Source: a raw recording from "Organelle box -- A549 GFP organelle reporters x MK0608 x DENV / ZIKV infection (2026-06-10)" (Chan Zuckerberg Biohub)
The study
A collection of live A549 human lung adenocarcinoma cells, each well with one GFP organelle marker and one mCherry virus reporter, uninfected or infected with dengue or Zika virus, with MK-0608 (an inhibitor of viral genome replication) or DMSO vehicle. It allows organelles and reporters to be compared across infection and drug conditions.

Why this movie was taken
It is one of 16 fields of Zika virus infection with 30 uM MK-0608 (well D4); fields of a well may overlap and are not independent replicates. Top left: GFP-SEC61B (endoplasmic reticulum), maximum projection that may not span the whole cell depth. Top right: label-free phase, one plane. Bottom left: mCherry pAL17, a Zika translocation sensor; from general knowledge, such sensors are anchored in the endoplasmic reticulum and move into the nucleus when cut by viral protease. Bottom right: merge, GFP green, mCherry magenta. Spinning-disk confocal, 0.352 µm per pixel, 4 frames at 0, 6, 12 and 18 h after the first; filming began a few hours after virus addition, dose not given. Contrast is fixed, gamma 0.7, and bright parts can saturate. Bleaching, drift and focus are uncorrected; cells can move, divide or detach unseen between frames.

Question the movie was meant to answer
Do the sensor's distribution, the endoplasmic reticulum marker or the cells change over 18 h in virus-exposed, drug-treated cells, and if so how and when?

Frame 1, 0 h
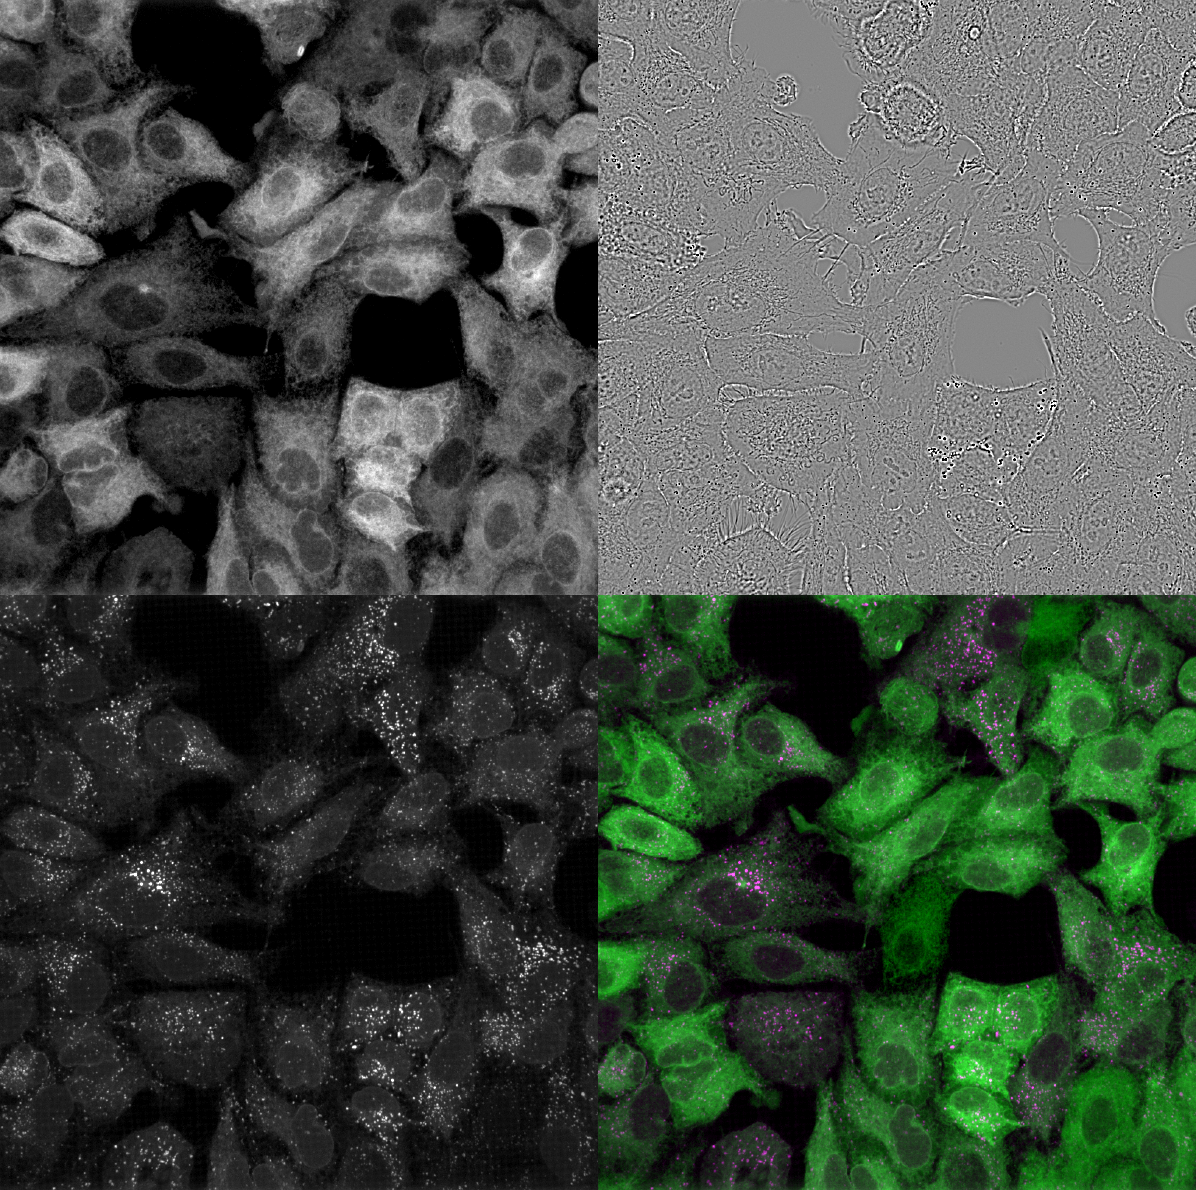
These A549 cells carry two reporters on the endoplasmic reticulum (ER), the membrane where Zika virus makes its proteins and copies its genome. SEC61B, a subunit of the protein-translocating channel, marks the ER. In other work, flaviviruses remodel this membrane into replication compartments, and their NS2B-NS3 protease cuts the polyprotein on its cytosolic side. The sensor should exploit that cut, freeing mCherry to enter the nucleus. MK-0608, a nucleoside analogue, should stop the viral polymerase from amplifying the genome, so little protease should accumulate beyond what incoming RNA encodes. The test is whether nuclei stay unfilled for 18 h.

The cells now look largely intact: they are spread in a near-continuous layer with cell-free gaps and a few rounded cells. SEC61B forms a fine network reaching the cell edges and outlines the nuclei, without obvious collapse into perinuclear masses; its level varies widely between cells, probably from uneven expression. The sensor is faint and diffuse, with bright puncta often clustered beside the nucleus, and a few cells show almost none. The puncta are possibly lysosomes, where mCherry resists digestion, or aggregates. Some nuclei carry weak sensor signal, but none is strikingly filled, so strong protease activity is not evident. Infection of individual cells cannot be judged.

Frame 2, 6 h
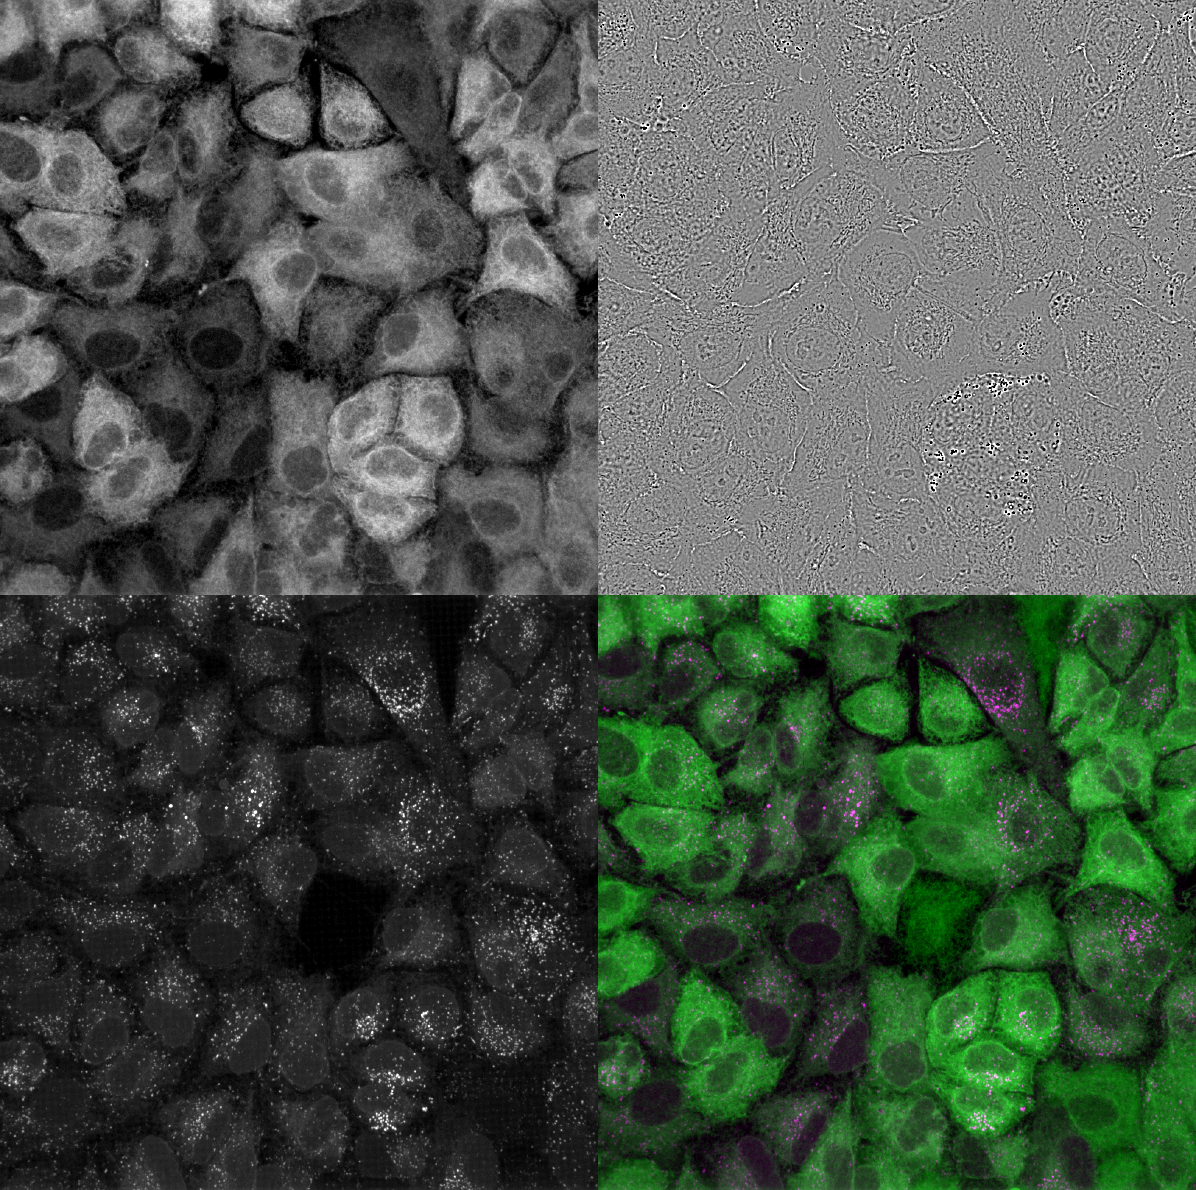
The cell layer has closed its gaps, so these virus-exposed, drug-treated cells are still motile and adherent. The large cell-free spaces of 0 h are now covered and the cells are packed more tightly. Spreading and migration must contribute; division probably does too, but six hours between frames hides it.

SEC61B still fills the cytoplasm and outlines nuclei, without a general shift into dense perinuclear masses. The SEC61B-bright cluster with refractile granules persists as a rounder, tighter group, its granules more prominent; these may be lipid droplets or vacuoles, and cannot be assigned to infection.

The sensor remains diffuse and punctate, with puncta gathered near some nuclei. Several nuclei hold faint, even signal. A cell just above that cluster has SEC61B but almost no sensor, suggesting that this signal is mCherry rather than background. Such signal existed at 0 h, no nucleus is strongly filled, and uninfected companion wells show the same faint nuclei, so the sensor's basal signal is the likeliest source. In vehicle-treated infected wells some nuclei are already filling by now, so a merely slow sensor is unlikely; the unfilled nuclei here fit replication held back by MK-0608, although lower infection in this well would look the same.

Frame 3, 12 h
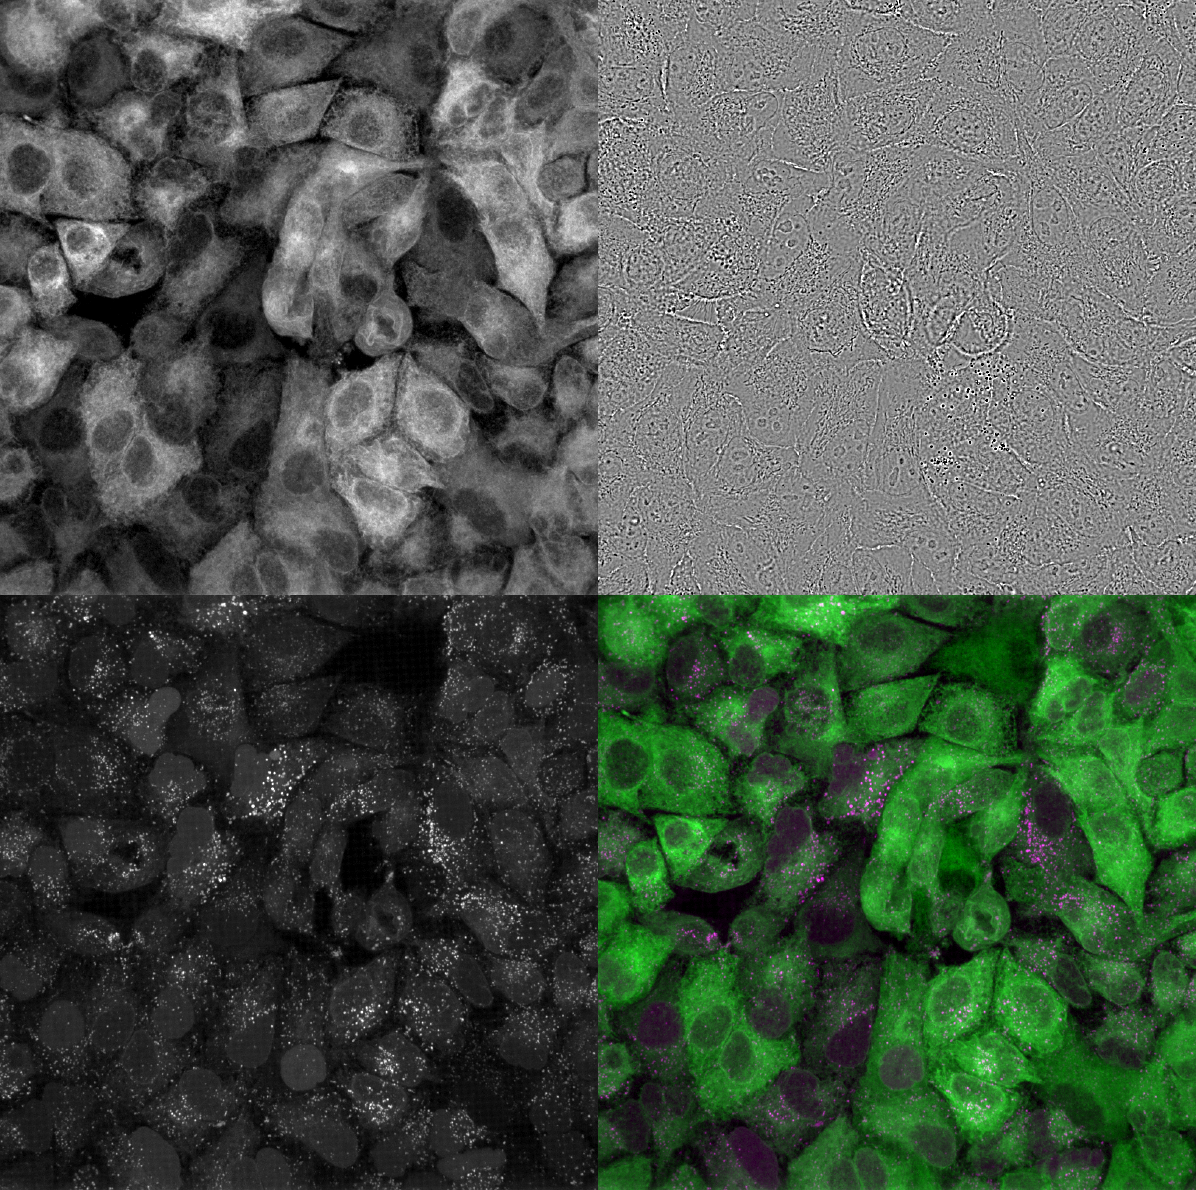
The sensor has begun to enter nuclei in a minority of cells. About half a dozen nuclei now carry smooth mCherry, the clearest at roughly twice the level around them: a few neighbours left of centre, and the cell just left of the SEC61B-bright cluster, whose nucleus is about 1.7 times brighter than at 6 h. Some ER-anchored sensor has probably been cut and its mCherry fragment imported. Uninfected companion wells show almost no such nuclei, so basal cleavage explains this poorly. Vehicle-treated infected wells already hold several times as many, so MK-0608 is probably restraining replication without abolishing it. Puncta persist.

SEC61B still fills most cells, but in a few with filled nuclei left of centre it has begun to gather in a loose, bright patch beside a lobed or elongated nucleus, possibly early viral ER remodelling. Cells above the cluster have become elongated and curved, crowding the sensor-negative cell into a narrow space. One rounded cell there and another farther left have SEC61B-poor cavities, possibly vacuoles, folds or engulfed material; similar cells occur without virus, so these need not reflect infection. The cluster has loosened and small gaps have opened, showing continued cell movement in a largely intact layer.

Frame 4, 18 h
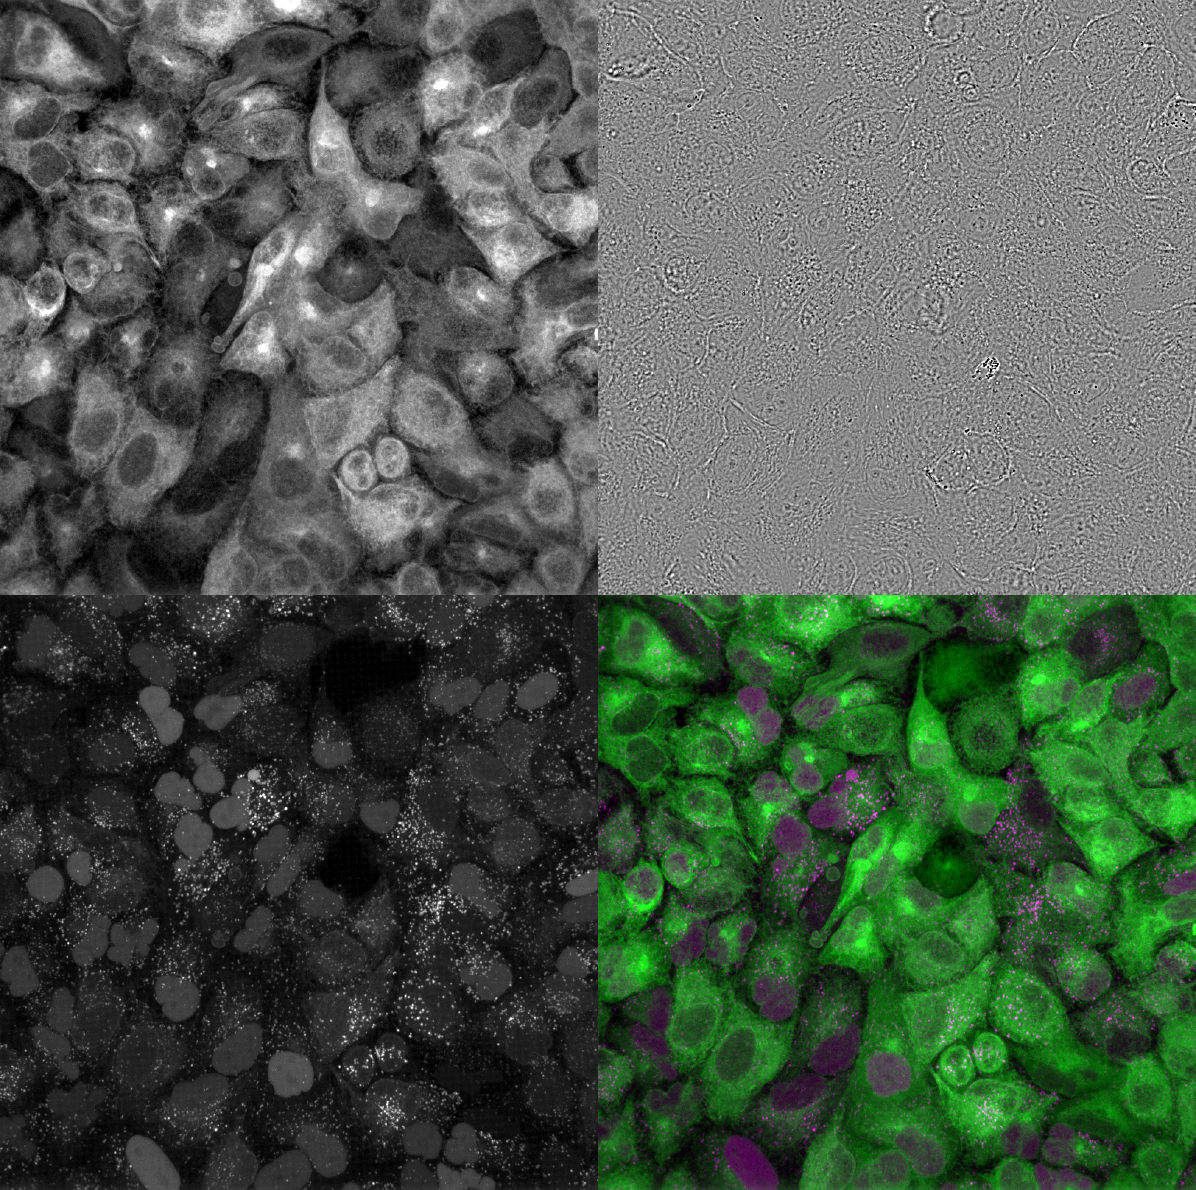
Viral protease activity is now the likeliest reading, and it varies from cell to cell. About 35 nuclei carry smooth mCherry above their cytoplasm, up from about half a dozen; they are scattered widely, with a bright group left of centre, while other cells, such as the SEC61B-bright neighbours at lower left, keep dark nuclei.

In many cells, often those with filled nuclei, SEC61B has gathered into a compact bright mass beside the nucleus. The cell left of the SEC61B-bright cluster shows a sequence: its nucleus filled by 12 h, and only now does it hold a compact SEC61B spot. In other work, Zika concentrates ER into perinuclear replication compartments (PMC10754076), and in A549 cells replication vesicles cluster on one side of the nucleus (PMC13288479). Several nuclei are indented around the masses, although lobed nuclei also occur without virus. Uninfected wells, with or without MK-0608, show almost no filled nuclei or compact masses, which argues against leakage, crowding or the drug as the cause. Vehicle-treated infected wells reached a similar number of filled nuclei by 12 h, so MK-0608 has probably delayed infection by about 6 h rather than stopped it.

The layer stays largely intact and its gaps have closed. Two small, matching round cells stand where one cell of the cluster was, and are probably its daughters. Rounded SEC61B-positive bodies near a tapered cell may be blebs or debris, but widespread death is absent.

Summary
These A549 cells carry an ER-anchored Zika sensor beside SEC61B, which marks the membrane where the virus replicates. Protease cutting should send mCherry into the nucleus; MK-0608 should limit protease by blocking genome copying. At 0 h SEC61B formed an extended network, and the sensor was diffuse and punctate, with only faint signal in some nuclei. By 6 h the cells had moved, spread and closed the large gaps, with little change in either reporter. At 12 h about half a dozen nuclei carried smooth mCherry above their cytoplasm, and SEC61B was beginning to gather beside a few of them. By 18 h about 35 nuclei were filled, unevenly between cells, and SEC61B had condensed beside many nuclei, several of them indented. This order fits late viral protease activity and ER remodelling that MK-0608 delayed rather than prevented. The layer stayed crowded and largely intact, without widespread death.

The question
Yes, all three changed. The sensor entered a few nuclei by 12 h and many by 18 h. SEC61B stayed broadly spread through 6 h, loosened into early juxtanuclear patches in a few cells at 12 h, then gathered beside many nuclei at 18 h. The cells closed their layer between 0 and 6 h and kept rearranging.

Companion wells help explain why. Uninfected cells, with or without MK-0608, show almost no filled nuclei or compact SEC61B masses over the same 18 h, so basal cleavage, crowding and the drug itself are poor explanations; a related dengue sensor likewise stayed out of nuclei in uninfected cells (PMC9640912). Vehicle-treated infected wells began filling by 6 h and had about as many filled nuclei at 12 h as these drug-treated cells at 18 h. MK-0608 therefore appears to delay the response by about 6 h, in line with its known inhibition of Zika replication (PMC4862633). Each condition is a single well here, so well-to-well differences in dose or density could contribute. Six-hour gaps hide the order of the two changes within most cells.

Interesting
1. Filled nuclei at 18 h are scattered widely, with a bright group left of centre where some were already filled at 12 h, while other cells keep dark nuclei. This could reflect local viral spread, shared ancestry or uneven sensor expression. The variation is clear, its cause uncertain. Frequent imaging with lineage tracking, then NS3 or double-stranded RNA staining of the same cells, would separate these.

2. At 18 h SEC61B masses sit in nuclear indentations, suggesting that ER accumulation deforms nuclei. Confidence is moderate for the masses, which uninfected wells lack, but low for the deformation: lobed nuclei occur in uninfected wells and here at 0 h. Electron microscopy of tracked cells, with uninfected controls, would test whether the masses are replication membranes that press on the nucleus.

3. Sensor puncta persist throughout and mostly lack matching SEC61B foci. They are about as abundant in uninfected wells, so they belong to the sensor rather than the virus. Lysosomes receiving ER by autophagy could explain them, because acid dims GFP more than mCherry. Confidence is low, since mCherry aggregates could look similar. LAMP1 labelling and bafilomycin, which raises lysosomal pH, would test it.

